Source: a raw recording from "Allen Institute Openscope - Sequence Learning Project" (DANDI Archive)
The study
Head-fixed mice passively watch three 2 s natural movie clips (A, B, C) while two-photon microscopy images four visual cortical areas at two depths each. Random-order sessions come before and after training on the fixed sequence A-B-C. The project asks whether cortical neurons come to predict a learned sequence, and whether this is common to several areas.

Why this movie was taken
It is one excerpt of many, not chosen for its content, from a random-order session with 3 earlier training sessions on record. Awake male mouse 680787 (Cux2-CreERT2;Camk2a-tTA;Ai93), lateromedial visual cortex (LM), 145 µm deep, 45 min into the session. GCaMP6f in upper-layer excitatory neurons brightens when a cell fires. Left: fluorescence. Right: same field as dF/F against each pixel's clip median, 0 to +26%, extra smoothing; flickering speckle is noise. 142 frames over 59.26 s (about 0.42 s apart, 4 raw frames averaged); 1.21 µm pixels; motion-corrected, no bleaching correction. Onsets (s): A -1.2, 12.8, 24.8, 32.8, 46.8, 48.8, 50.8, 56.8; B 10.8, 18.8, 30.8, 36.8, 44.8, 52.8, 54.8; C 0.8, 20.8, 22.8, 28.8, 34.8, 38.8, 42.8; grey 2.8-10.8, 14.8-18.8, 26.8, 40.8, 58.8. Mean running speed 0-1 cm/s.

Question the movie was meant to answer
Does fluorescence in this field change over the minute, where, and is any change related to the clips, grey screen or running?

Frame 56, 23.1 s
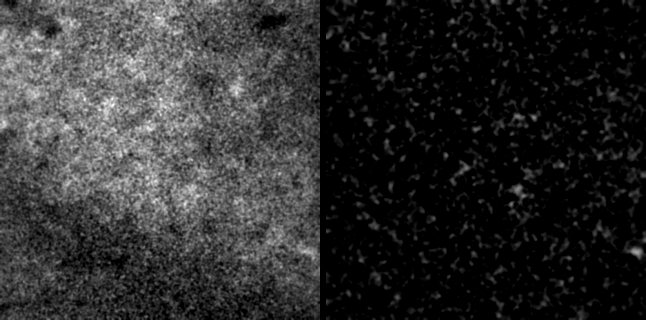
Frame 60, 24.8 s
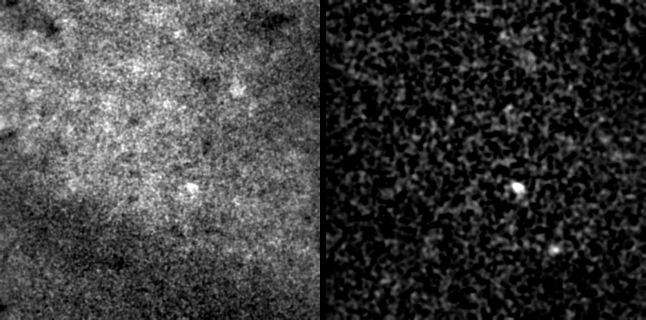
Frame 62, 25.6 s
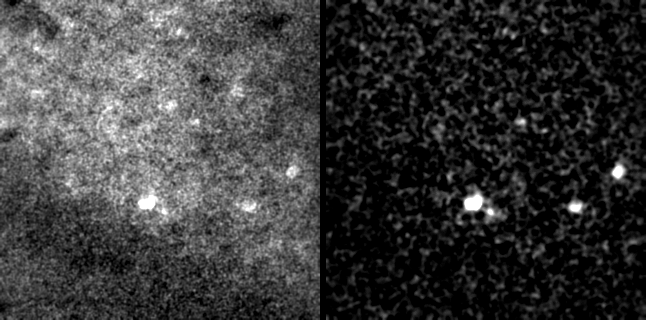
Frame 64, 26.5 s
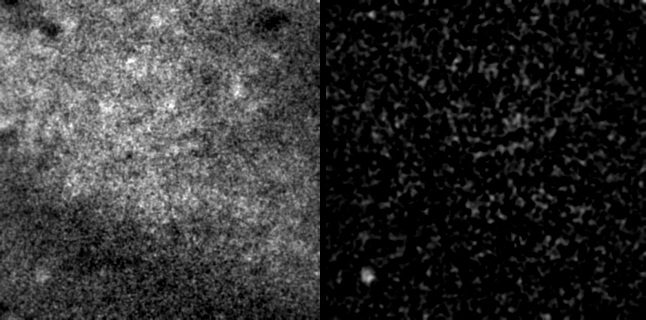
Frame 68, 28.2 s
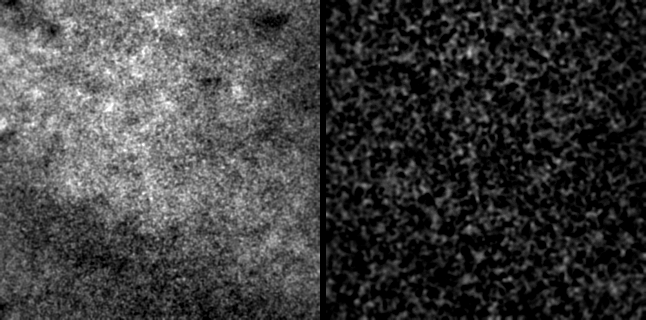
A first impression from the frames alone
The cells that answer the same clip moments partly change near the middle of the minute. Several separate matches change in the same interval, about 26-36 s. The mid-field late-C cell fires at 2.5, 22.7, 24.8 and 30.7 s but is silent at 40.8 s, when another late-C site (36.6, 40.8, 44.6 s) is active. The early-A leader and the outermost early-A cell are last seen at 25.6 s. The late-B cell is weak or silent in the first two B clips and strong from 32.4 s. Of the sources lit 0.7-0.9 s into C, only the edge source is shared by the 1.7, 23.5 and 43.7 s frames. All three 3 s periods with 1 cm/s of running lie before 30 s. A change of state that selects different members of each ensemble is one guess. A depth drift of a few micrometres could also swap cells, although fine structure looks unchanged.

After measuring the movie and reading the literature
Clip-locked cells partly swap halfway through the minute
In one minute of imaging, some spots in the visual cortex that answered a particular instant of a repeated film clip fell silent around 30 seconds in and others began to answer, while more than half of the most reliable spots carried on; the cause was not measured and a gradual change is not excluded.

What cannot be settled comes first. The cause is untested, because eye position, pupil and depth are not in the movie, and a shared abrupt step is only moderately supported. A boundary found in two clips predicts the third at p=0.046 to 0.059, and smooth drift imitates the step in up to one simulated run in eight.

What is seen is narrower but real. In this field of lateromedial visual cortex, small sites answer repeatable instants of three film clips and are nearly silent during grey. Of 45 site-and-clip pairings that repeat at the same instant, 28 answer only before or only after 30 s, where shuffled pass order gives 16 (p=0.0005). Of the 17 most reliable, 7 are exclusive against about 2 expected, with one probable duplicate, and 10 answer in both halves. The first reader's examples hold: early-A and late-C sites fall silent, and other late-C, mid-C and late-B sites appear. Some do not fit 30 s: two late-A sites begin only at 46.8 s.

Across 104 sites, passes of one clip resemble each other twice as much within halves as between them (0.32 v 0.155; p=0.001 over all boundaries). Different clips show no such split, so this is not wandering background activity. Removing adjacent or odd passes does not abolish it; removing the visible switchers does.

Processing is an unlikely source. I used the fluorescence panel, not the dF/F panel. Averaging four frames makes brief events miss or straddle frames, which adds scatter but has no reason to follow halves. The baseline median is one value per pixel. Sites are not segmented cells, and two lie at the cropped edge. The one-minute excerpt does matter: it cannot show whether lost sites return. A small focus shift stays possible, since structure agreement is 2.4 SD below random halves and a few resting levels changed, though not in the direction of the responses.

A state change, the first reader's guess, is possible. I add a lasting gaze shift, which would put other film content on each receptive field. My search for the resulting displacement found nothing significant (p=0.18). Gradual drift of unreliable responses is nearly as likely.

None of five other movies shows the clean clip-specific split; four lose similarity with time, three with general drift. The nearest opened paper, PMC9481246, already links blockwise loss of movie similarity to behavioural state over more than an hour. Only the timescale and area are left as new. Pupil and eye traces, companion planes and later passes would decide.

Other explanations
1. Gradual drift or chance runs of unreliable natural-movie episodes, about 0.42. For: calibrated drift simulations match the step-fit ratio in up to 12.5% of runs; held-out p 0.046-0.059; similarity falls with lag in 4 of 5 other movies; only 7 passes per clip scored; some sites change at 46.8 s. Against: order-shuffled p=0.001, which rejects unordered variability but not smooth drift; most simulations give the observed ratio in under 5%.
2. Focus drift of 1-2 um, about 0.09. For: early/late fine structure 0.9752 v 0.9764 +/- 0.0005 for random halves, about 2.4 SD low, similar to a lateral shift of about 0.25 px in effect; resting brightness fell at (47,310), 15.2 to 9.6, and (188,307), 53.0 to 39.6, and rose at (187,191), 15.7 to 24.3. Against: these changes do not follow gain or loss of responses ((188,307) gains while dimming, (187,191) loses while brightening); other sites mostly flat; cell-sized structure looks the same; 20-frame blocks 0.929-0.936 with no trend; stable sites lie among changing ones. The metric falls to 0.868 in rec_16014904, though that may be activity, so there is no true focus control. No reference stack.
3. Context of the preceding clip, about 0.04: C after grey (28.8 v 42.8) and A after B (12.8 v 32.8, 46.8, 56.8) differ despite the same predecessor; longer histories untested.
4. Display, bleaching, lateral motion, splice: excluded (global mean 904-934; shifts <=0.2 px; no repeated frames).

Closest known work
Nearest: PMC9481246 (Sadeh and Clopath 2022, passages opened). Same: mouse visual cortex, repeated natural movie, blockwise similarity that drops when pupil or running changes. Differs: 30 s movie, blocks over an hour apart, Neuropixels, 1 s bins; behaviour measured, here it is not. PMC8397750 (Xia 2021, opened): sparse, well-timed movie episodes whose gain changes independently; differs: weeks, V1. PMC8397766 (Marks and Goard 2021, opened): movie drift over weeks; large eye movements rare. PMC13082715 (opened): locomotion changes responses to particular stimuli; pooled tuning. PMC10506534 (opened): saccades in head-fixed mice; not lasting gaze and movie ensembles. Deitch 2021 not opened, known only through citation in PMC9481246. Left as new: only the scale, tens of seconds, in one LM layer 2/3 field with 2 s clips.

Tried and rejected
Rejected: display, splice, lateral motion; general activity drift, different-clip excess 0.004; carry-over between adjacent passes; odd 18.8 and 20.8 s passes as sole cause; field-wide replacement, 10 of 17 reliable units stay. Came out negative or weak: coherent spatial shift p=0.18; held-out boundary p 0.046-0.059; mean contrast among reliable units p=0.10. First drift simulation unusable, similarity 0.6 v 0.24; replaced by calibrated one, whose spread is still smaller (SD 0.09-0.10 v 0.13).

